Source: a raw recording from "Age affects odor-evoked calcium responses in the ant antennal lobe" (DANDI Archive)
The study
The authors image odour-evoked calcium in the antennal lobe of living clonal raider ants (Ooceraea biroi), using five general odorants, two alarm pheromones and paraffin oil solvent, to ask whether odour coding differs between ants about two weeks old (nurse-like) and two months old (forager-like).

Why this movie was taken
It is one of many trials in that collection, not chosen for what it shows. A 15-day-old worker (clonal line B; ie1-DsRed, ObirOrco-QF2, 15xQUAS-GCaMP6s) receives 3% 3-hexanone, a general odorant, triggered from 2.4 to 7.4 s. GCaMP6s reports calcium in Orco-positive olfactory sensory axons in the glomeruli. Right antennal lobe; up is lateral, right is anterior, though the picture may be rotated or mirrored. Two-photon; 40 volumes, 1.21 s apart, 0 to 47.18 s; 0.385 µm per pixel. Top row: mean of 4 planes 25-70 µm deep; bottom: 4 planes 85-130 µm deep; other depths are missed. Left: fluorescence, contrast set separately per row. Right: dF/F against the first 3 volumes (dark grey none, brighter a rise, black a fall), smoothed. Planes are aligned in x and y only; depth movement can cause flicker or mottling, and bleaching is uncorrected.

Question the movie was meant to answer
Does calcium in the antennal lobe change around the 3-hexanone stimulus in this young ant, and if so where, when and for how long?

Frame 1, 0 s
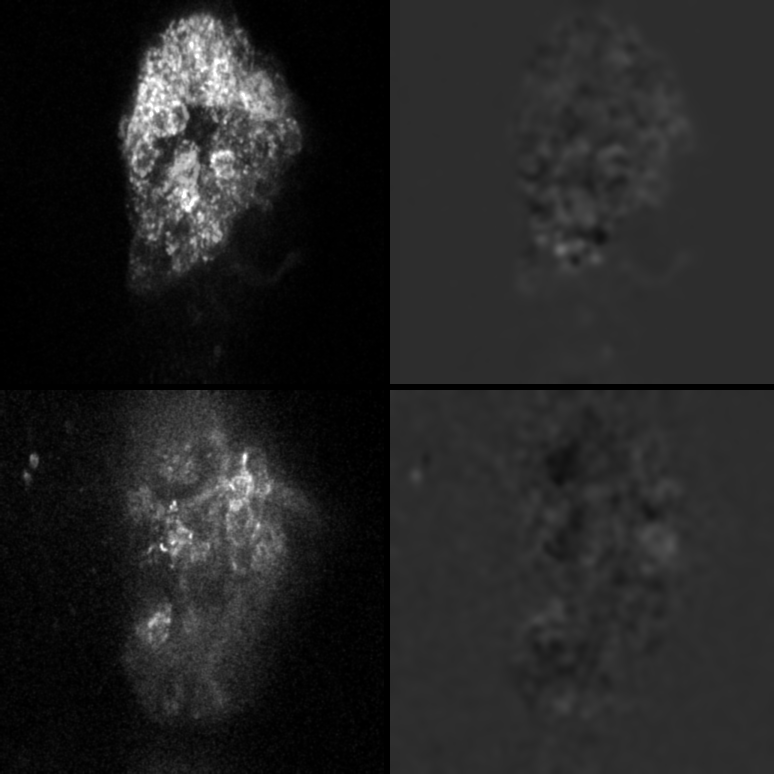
The antennal lobe is the ant's first olfactory relay. Olfactory sensory neurons in the antenna send axons here, and in insects generally those expressing the same odorant receptor converge on one glomerulus, where they drive projection neurons and local interneurons. Odour opens receptor-Orco channels and the neurons fire. Calcium then enters their terminals and triggers transmitter release. GCaMP6s reports that presynaptic calcium, so an odour should appear as a pattern of active glomeruli; the downstream neurons are unlabelled. The trial asks which glomeruli 3-hexanone recruits in this young worker, and for how long.

The lobe is now at rest, before the odour trigger at 2.4 s. In the shallow planes, sensory terminals fill closely packed glomeruli, some with brighter rims, around an unlabelled core that is probably fibres or other neuropil lacking Orco axons. Deeper, the signal is dimmer, with a few distinct glomeruli and strands that are probably axon bundles. This resting brightness reflects GCaMP level and axon density as well as calcium, so it does not identify active glomeruli. The dF/F maps are near zero, as expected for a volume within its own baseline. One slightly raised anterior patch in the deep planes could be spontaneous activity, noise or small depth movement, but cannot be an odour response.

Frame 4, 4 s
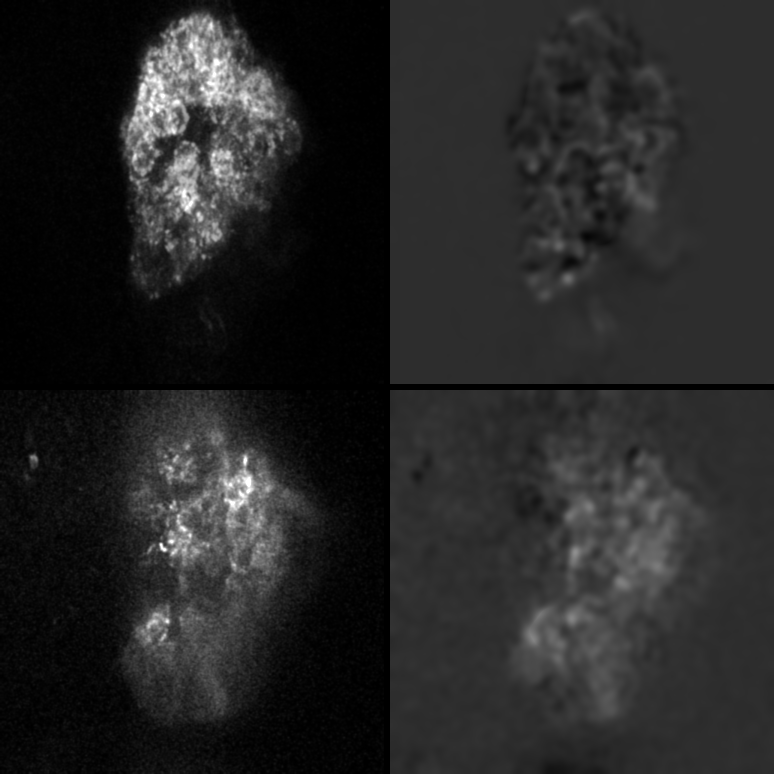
The antennal lobe may be starting to respond, but this first volume after the odour trigger does not yet show a convincing glomerular pattern. In the deep planes, dF/F is modestly raised, by roughly 20%, across much of the anterior lobe and around a distinct medial-posterior glomerulus. Sensory terminals taking up calcium as Orco neurons fire could produce this.

Tissue movement in depth is at least as likely. Before the trigger, that glomerulus and the anterior patch noted at rest both dimmed sharply and recovered within one volume, so large swings there do not need odour. In another trial of this ant, with ethanol, the same anterior-lateral region rose just as much in this volume. Now the shallow lobe's medial edge extends slightly, thin strands appear beyond it and a curved strand beside it fades, and dF/F follows outlines rather than filling whole glomeruli, with no clear shallow activation. Such shifts probably come from body or muscle movement or haemolymph pulsation. A true response should strengthen in the same glomeruli over the next volumes while their anatomy stays steady.

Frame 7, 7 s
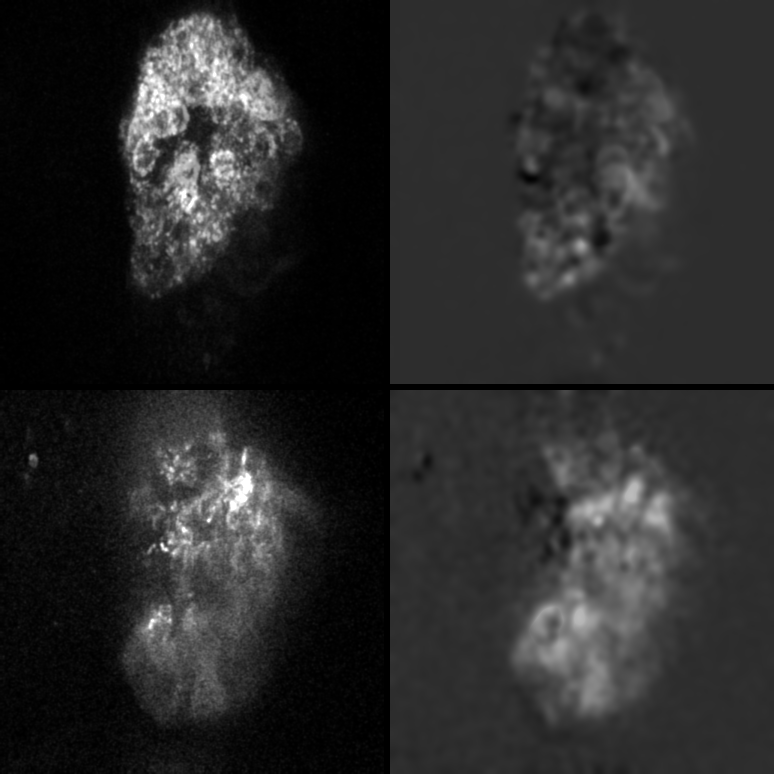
The deep antennal lobe now gives a better case for an odour response. Through the odour pulse, dF/F climbs along an anterior-lateral band of terminals, from about 20% at 5 s to 40% at 7 s, and in a small patch beside the medial-posterior glomerulus, from about 25% at 4 s to 60%. Such a build-up fits Orco axons firing while odour persists, with calcium and the slow GCaMP6s signal accumulating. The shallow anatomy at 7 s closely resembles that at 0 s, so a change of depth alone explains the rise poorly.

Movement still contributes. Axon clusters just posterior to the band darken, the medial-posterior glomerulus loses much of its ring, and another bright patch medial to it at 6 s is gone one volume later, probably too fast for GCaMP6s decay alone. The brightest glomerulus in the band, hollow-rimmed at rest, now looks filled, but much of it has reached the display ceiling, so rising calcium could do this without movement. The rise also spreads across most of the deep lobe, so several glomeruli or out-of-focus light may be involved. Shallow terminals show only fluctuating anterior and medial rises. Decay of the anterior-lateral band after odour offset would favour calcium; persistence would favour a depth shift.

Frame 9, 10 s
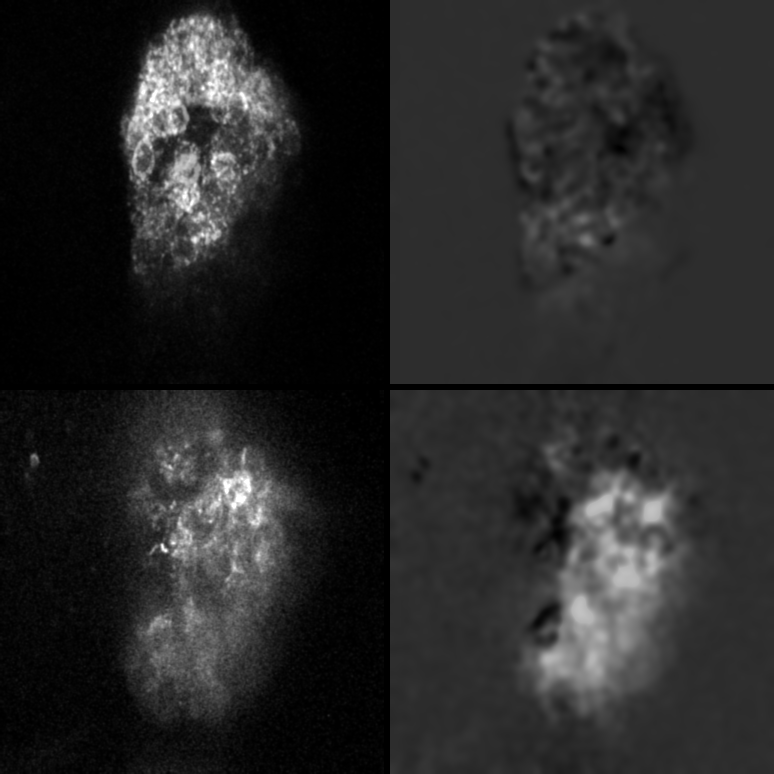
The deep antennal lobe stays raised after the odour pulse should have ended, and although the tissue moves again, part of this is probably calcium. The most useful step comes just after offset. At 8 s, dF/F strengthens to about 60% in the anterior-lateral band, 45% centrally and 80% in the patch beside the medial-posterior glomerulus while the anatomy barely changes, as expected if sensory terminals still hold calcium. Lingering odour and slow GCaMP6s kinetics could explain a peak this late.

By 10 s new strands and rims appear in the central lobe, the anterior-lateral band drops back to about 40%, and part of the medial-posterior glomerulus falls below baseline. The brightest deep glomerulus looks hollow-rimmed again, partly because it is less overexposed in the display. The shallow lobe loses its medial tip and its anterior edge dims, which inhibition of a few axon types would hardly produce together; a depth shift probably did. The central terminals and the patch beside the medial-posterior glomerulus nevertheless hold their signal through that shift, which favours calcium there. The diffuse rise between them remains ambiguous, and the shallow glomeruli show no clear response.

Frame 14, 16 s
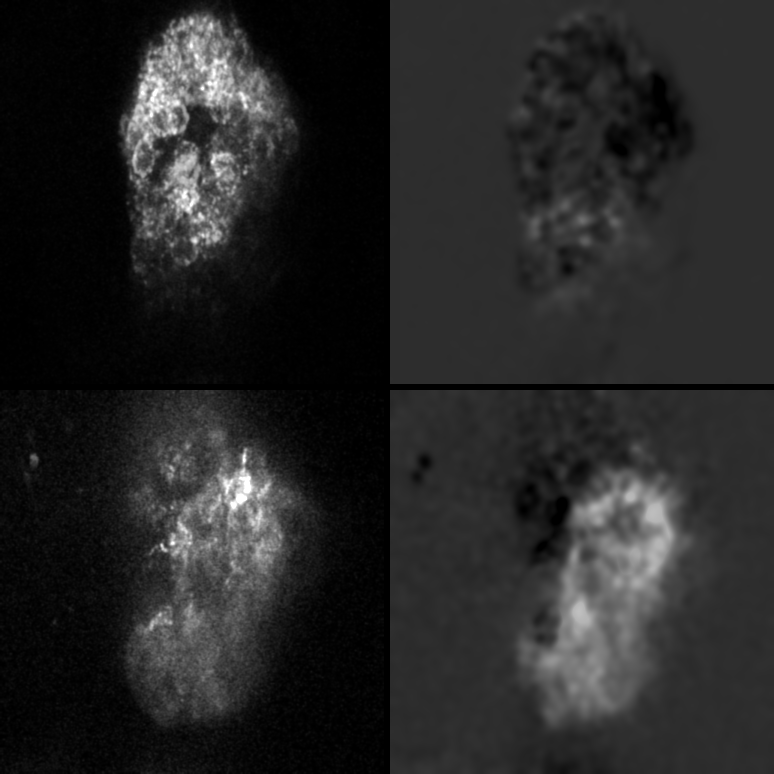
The deep antennal lobe is probably recovering, with calcium falling in Orco axon terminals while movement interrupts the decay. At 11 and 15 s, the anterior edge and the medial-posterior glomerulus brighten abruptly. The glomerulus falls back within one volume both times; the anterior edge does so after 11 s but only in part after 15 s. Similar deep rims and strands appear together both times, and tissue returning to a similar depth explains these flashes better than repeated firing.

Volumes with similar anatomy are the fairer comparison. From 10 and 12 s to 13 and 16 s, the central terminals fall from about 50% to 30%, and the 15 s flash is weaker than the 11 s one. This gradual fall fits calcium clearance plus slow GCaMP6s decay, although bleaching or drift could contribute. The lobe remains well above baseline about 8 s after nominal offset. The small patch beside the medial-posterior glomerulus is now among its strongest sites and varies much less with the flashes than that glomerulus does; lingering odour or a lasting depth shift could help sustain it. Shallow terminals still show no clear response, and their anterior dimming at 16 s probably reflects movement.

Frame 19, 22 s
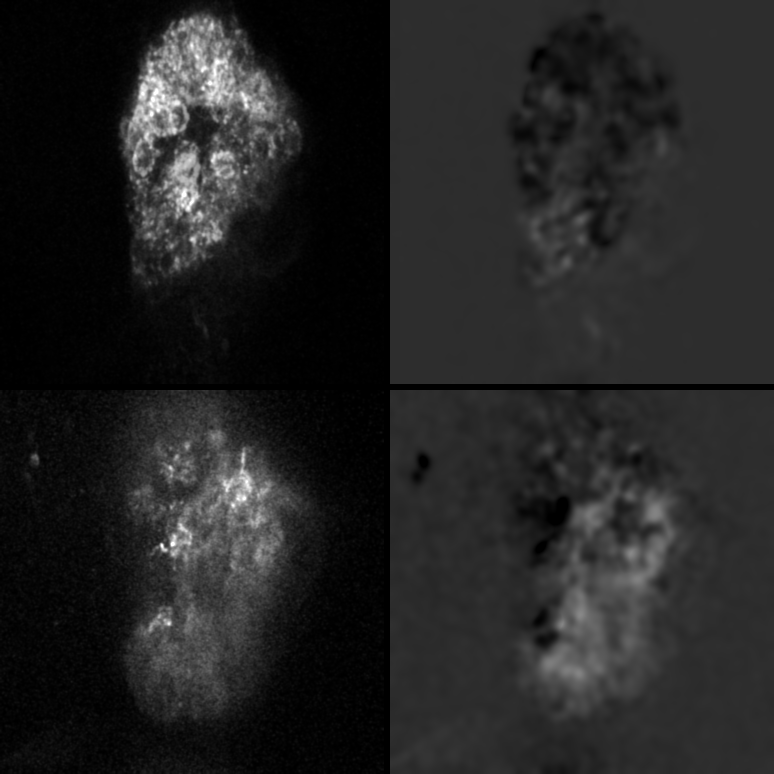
The deep antennal lobe continues its slow recovery, which fits calcium clearing from Orco axon terminals, with movement still superimposed. At 17 s the anterior edge and the medial-posterior glomerulus flash together, then lose most of that gain by 18 s, repeating the synchronous pattern of 11 and 15 s that probably marks a depth shift.

The fairest comparison is 16 with 21 s: the same anterior ring and central patch are raised at both, but dF/F is lower at 21 s. The further drop at 22 s is less reliable, because the brightest anterior cluster dims while a speckled posterior-lateral one sharpens, as a change in depth would produce. A weak, diffuse rise still outlasts nominal odour offset by about 15 s, long for GCaMP6s decay alone, so lingering odour or a lasting depth offset probably contributes.

Shallow terminals stay slightly below baseline over most of the lateral lobe, more like bleaching or drift than glomerulus-specific inhibition.

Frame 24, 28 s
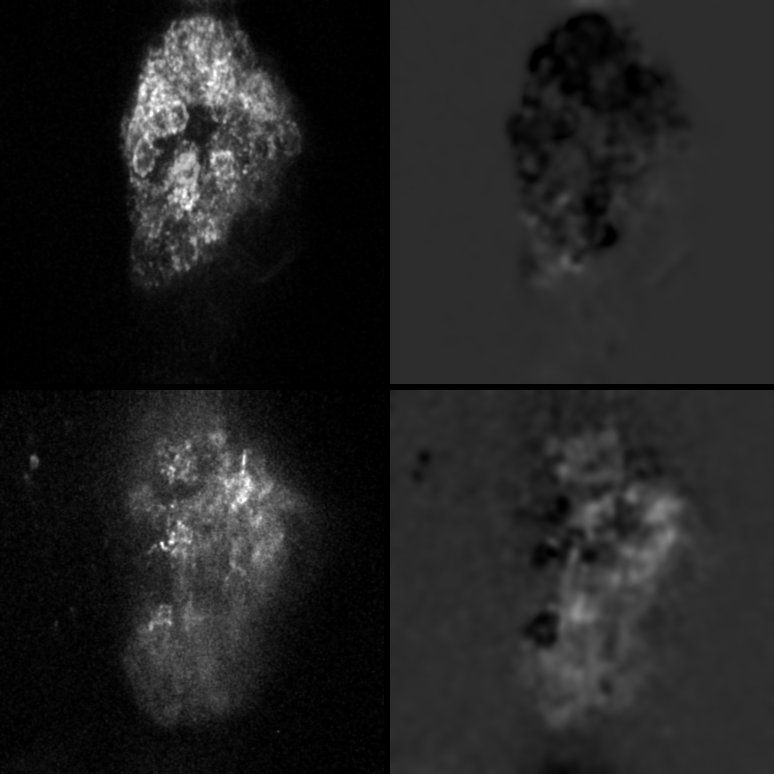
Orco axon terminals show no clear new odour response. The deep lobe probably continues its slow return toward rest, though movement makes the course uneven. dF/F rises modestly at 23 s. At 25 s an anterior patch flares, the medial-posterior glomerulus partly recovers from its dimming and the shallow anterior edge darkens; one volume later the flare has largely gone. GCaMP6s would rarely clear so fast, so this is probably another depth shift, like those at 11, 15 and 17 s, rather than renewed firing.

By 28 s the medial deep lobe is weaker than at 22 s, while an anterior band and a small central patch remain raised about 20 s after nominal offset. A lateral patch appears at 27 s and persists, but nearby terminals darken as it does, so displacement is likelier than delayed recruitment. Shallow terminals fall further below baseline, most broadly in the lateral lobe, which favours bleaching or drift over odour-specific inhibition.

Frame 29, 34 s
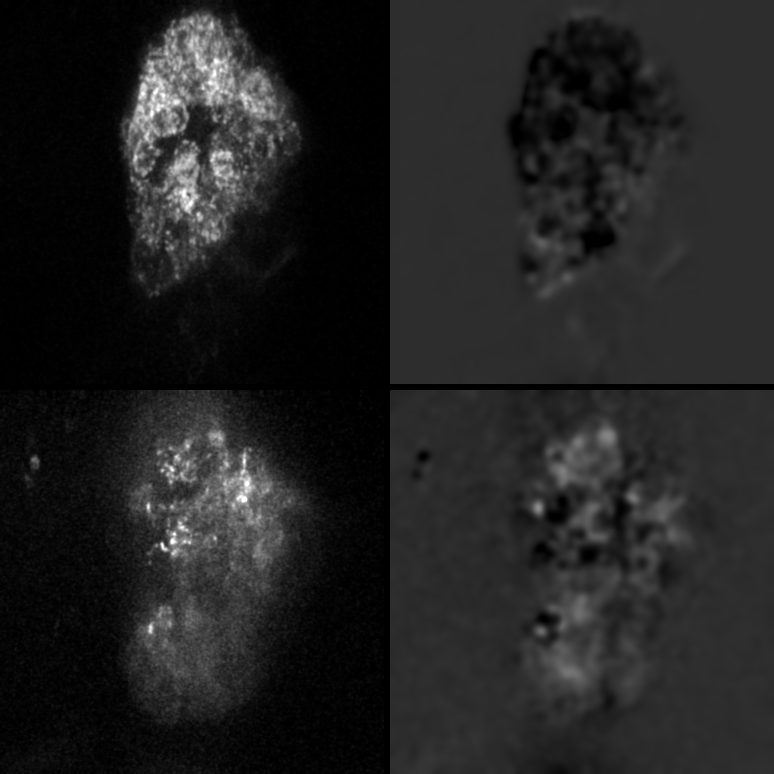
The deep lobe's remaining anterior rise now subsides, bringing those Orco axon terminals close to baseline about 26 s after nominal odour offset. The anterior edge is still about 20% above baseline at 29 s, drops to about 6% by 30 s and is only a faint patch by 33 to 34 s. Slow calcium clearance may be finishing, but much of the loss occurs within one volume as dark gaps open among neighbouring terminals, so a depth shift probably contributes. Terminals beside the medial-posterior glomerulus recover later, still about 20% above baseline at 34 s.

The lateral patch nearly vanishes at 31 s, then returns at 33 s, too abruptly for ordinary recovery and renewed odour drive; this strengthens the displacement reading. From 31 s a sharp posterior spot of axon terminals brightens beside darkened ones, and by 34 s the medial-posterior glomerulus has a bright point inside its dimmed outline. Such bright-dark pairs suggest different axon tips entering the imaged depths, although local spontaneous calcium cannot be excluded.

Shallow terminals remain broadly below baseline, while their medial tip comes and goes, again pointing to movement plus probable bleaching.

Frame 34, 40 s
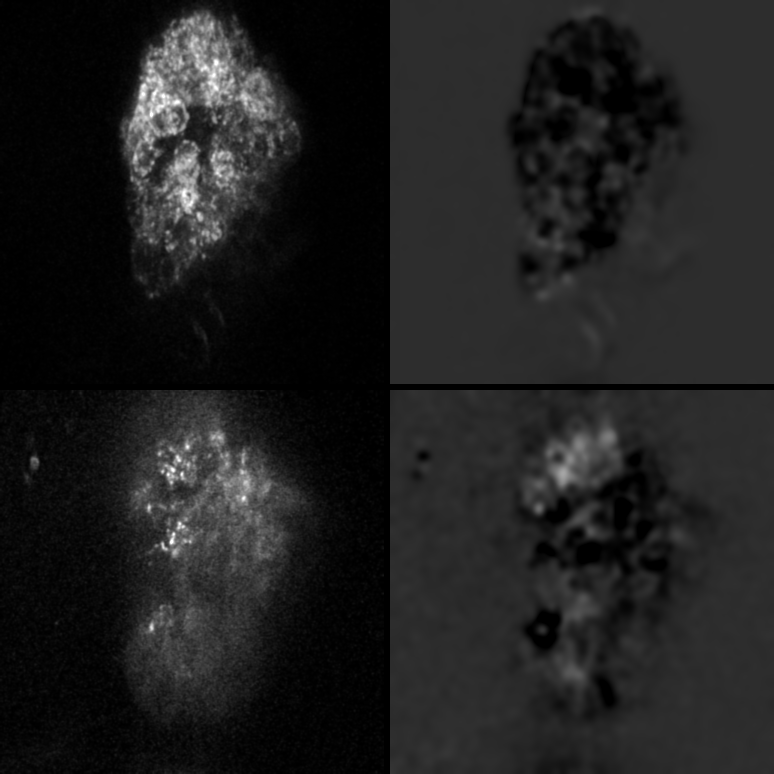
The odour response appears to be over in the deep lobe, and what remains looks more like displaced tissue than renewed firing. Orco axon terminals in the central and anterior lobe fall below their pre-odour level by 35 s and mostly stay there, and the medial patch weakens too. Finished calcium clearance would return them to baseline but not below it, so bleaching or a lasting depth shift probably adds to the loss.

The lateral patch strengthens to nearly 40% at 38 to 39 s and weakens by 40 s, about 30 s after nominal offset. A similar patch forms in this ant's ethanol trial, so it does not need 3-hexanone; its persistence across volumes leaves room for local spontaneous calcium. However, the anterior edge rises and fades at 36 and 38 s, while the medial-posterior glomerulus briefly becomes a bright partial rim around a dark centre at 38 s, then reverts to a dark ring with a bright point. Such reversals favour movement.

Shallow terminals stay about 15% below baseline on average. At 38 s they break into a coarse bright and dark mottle with little change in that average, and the mottle softens by 40 s as thin medial strands enter the imaged depths. Movement thus redistributes signal on top of a slower loss that is probably bleaching.

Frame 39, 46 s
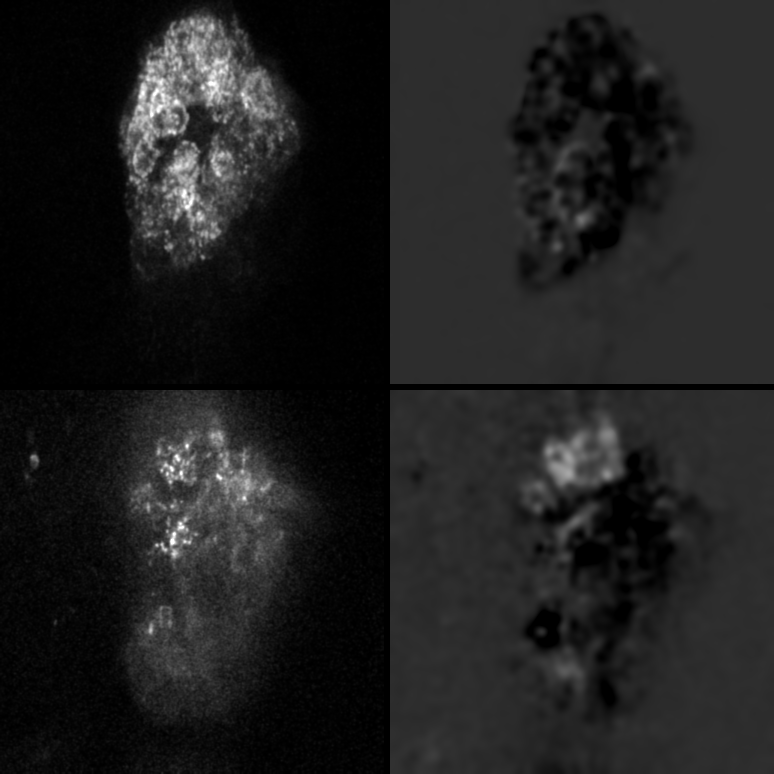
The antennal lobe ends the trial without a convincing new odour response; tissue movement probably drives most of this late change. The deep lateral patch and the anterior edge trade places. The patch weakens and nearly vanishes at 44 s while anterior axon terminals rise and the medial-posterior glomerulus loses much of its dark ring. By 46 s the patch is strong again, the anterior terminals are below baseline and the ring has returned. A tilt or depth shift explains this synchronised reversal better than opposite calcium changes, since GCaMP6s would rarely clear the anterior rise within one volume. This weakens the spontaneous-calcium reading offered at 40 s for the patch.

Shallow terminals stay mostly below baseline, and their medial tip and strands fade at 46 s.

These late shifts also show how much movement alone can do. At 45 s the anterior edge gains only about 15% and the anterior-lateral band about 5%, against peaks near 75% and 60% around 8 to 11 s. The earlier deep rise, which built through the odour pulse and faded over tens of seconds, is therefore probably a calcium response in Orco axons. Its exact duration stays uncertain because movement and bleaching blur the return to baseline.

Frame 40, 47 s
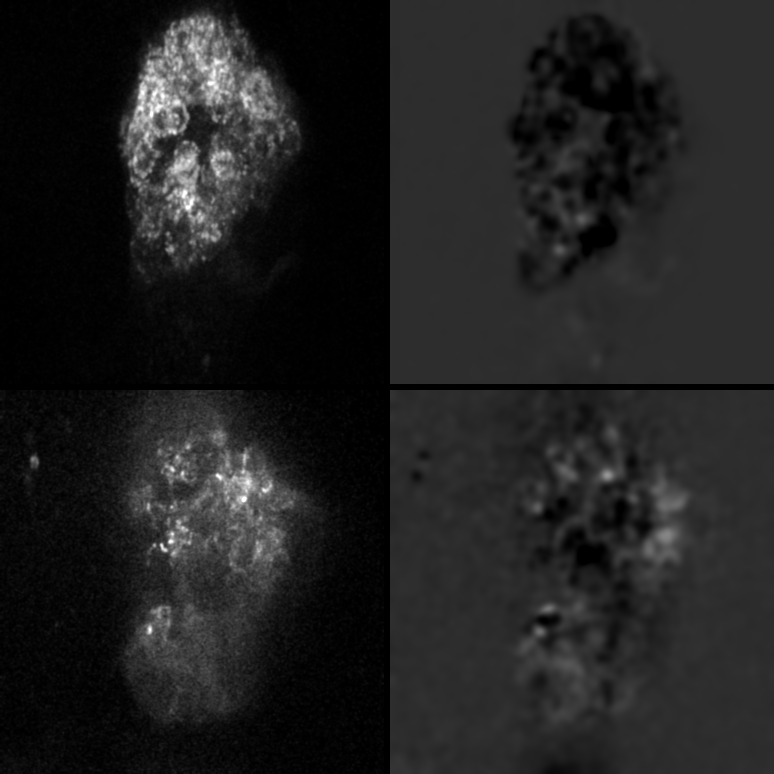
The antennal lobe shows no new odour response in this last volume; the tissue has probably shifted in depth again. The exchange noted at 44 to 46 s reverses within one 1.2 s step. The deep lateral patch breaks up into a few small spots, Orco axon terminals along the anterior edge rise from about 20% below to 10% above baseline, and the medial-posterior glomerulus swaps its dark ring for bright points flanking a dark centre. A curved strand reappears beside the shallow lobe in the same volume. GCaMP6s in one set of terminals would rarely decay this fast just as distant terminals brighten, so calcium is the weaker explanation.

Shallow terminals end mostly below baseline, consistent with bleaching plus drift.

This anterior rise, about 40 s after nominal odour offset, shows that movement can brighten the edge, but it is several times smaller than the rise after odour. The trial therefore supports a probable deep response to 3-hexanone, strongest in the anterior-lateral band, the anterior edge and a patch beside the medial-posterior glomerulus. Individual glomeruli and an exact end time cannot be fixed.

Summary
In the antennal lobe, Orco axons bring odour signals from the antenna into glomeruli, and GCaMP6s reports calcium in their terminals. At 0 s the terminals are at rest: shallow glomeruli are closely packed around an unlabelled core, while deeper ones are dimmer with scattered bright clusters. Tissue already moves before the trigger.

From about 4 to 5 s, dF/F rises in the deep lobe, builds to about 40% along an anterior-lateral band by 7 s, and reaches about 60% at 8 s while the anatomy holds fairly still. At 10 s the rise is broad, running from anterior to medial, although part of the medial-posterior glomerulus has fallen below baseline. A patch just beside that glomerulus reaches 80 to 90% at 8 to 11 s and fades steadily. The rise weakens unevenly through 16 and 22 s, and the anterior part is close to baseline by 30 to 34 s, the patch a few seconds later. Synchronous flashes at 11, 15, 17 and 25 s probably reflect depth shifts. From 35 s, much of the central and anterior deep lobe falls below baseline, while lateral and anterior patches exchange brightness at 44 to 47 s. Shallow terminals mostly drift downward, by about 15%, probably through bleaching plus movement.

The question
Yes, probably: calcium rises in the deep lobe around the 3-hexanone pulse. The best evidence is the build-up through 7 s, the increase at 8 s with little anatomical change, and a slow decay seen both in the calmer volumes and in the flashes: the band stands at about 10% in a flash-like volume at 2 s, 52% at 11 s, 38% at 17 s, 21% at 25 s and 4% at 45 s. Volumes with similar shallow anatomy at rest and late in the trial lack the rise. Other trials agree. This ant's repeat 3-hexanone trial shows a smaller, briefer deep rise peaking at 7 s, while its ethanol trial shows only a transient at 4 s. Two other young ants given 3-hexanone also brighten in the deep lobe from about 7 s, and stay raised for much longer. The signal here peaks at roughly 8 to 11 s and lasts until about 30 s. Its onset is uncertain because the ethanol trial also brightens at 4 s, and movement and bleaching blur its end. Shallow glomeruli give no convincing response. Without a paraffin oil trial, an effect of air flow or solvent is not excluded, and individual glomeruli cannot be identified.

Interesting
1. Several shallow glomeruli have bright rims and dim centres at 0 and 10 s. Sensory terminals may concentrate in an outer shell, as described in honeybees, leaving the core to other neurons. I am fairly confident of the rims, less so of the arrangement. Co-staining for GCaMP, a synaptic marker and filled projection neurons would test it.

2. The deep rise outlasts the odour by about 20 s and spreads between distinct glomeruli. Lingering odour, sustained firing, out-of-focus signal or a depth offset could explain it. The gradual decay gives me moderate confidence that part of the tail is neural; the repeat trial in this ant was briefer and those in other ants longer, so its length varies. Odour-concentration recordings, repeated trials with paraffin oil, and a calcium-insensitive marker in the same axons would separate these.

3. Deep clusters look more speckled at 40 and 47 s, and the medial-posterior glomerulus contains bright points. Different axon varicosities may have entered the imaged depths, which I favour; local spontaneous calcium or light-induced stress is possible. The lateral patch also grows in this ant's ethanol trial, so that change is not specific to 3-hexanone. Finer depth sampling with three-dimensional alignment, plus trials without odour at different laser powers, would distinguish them.

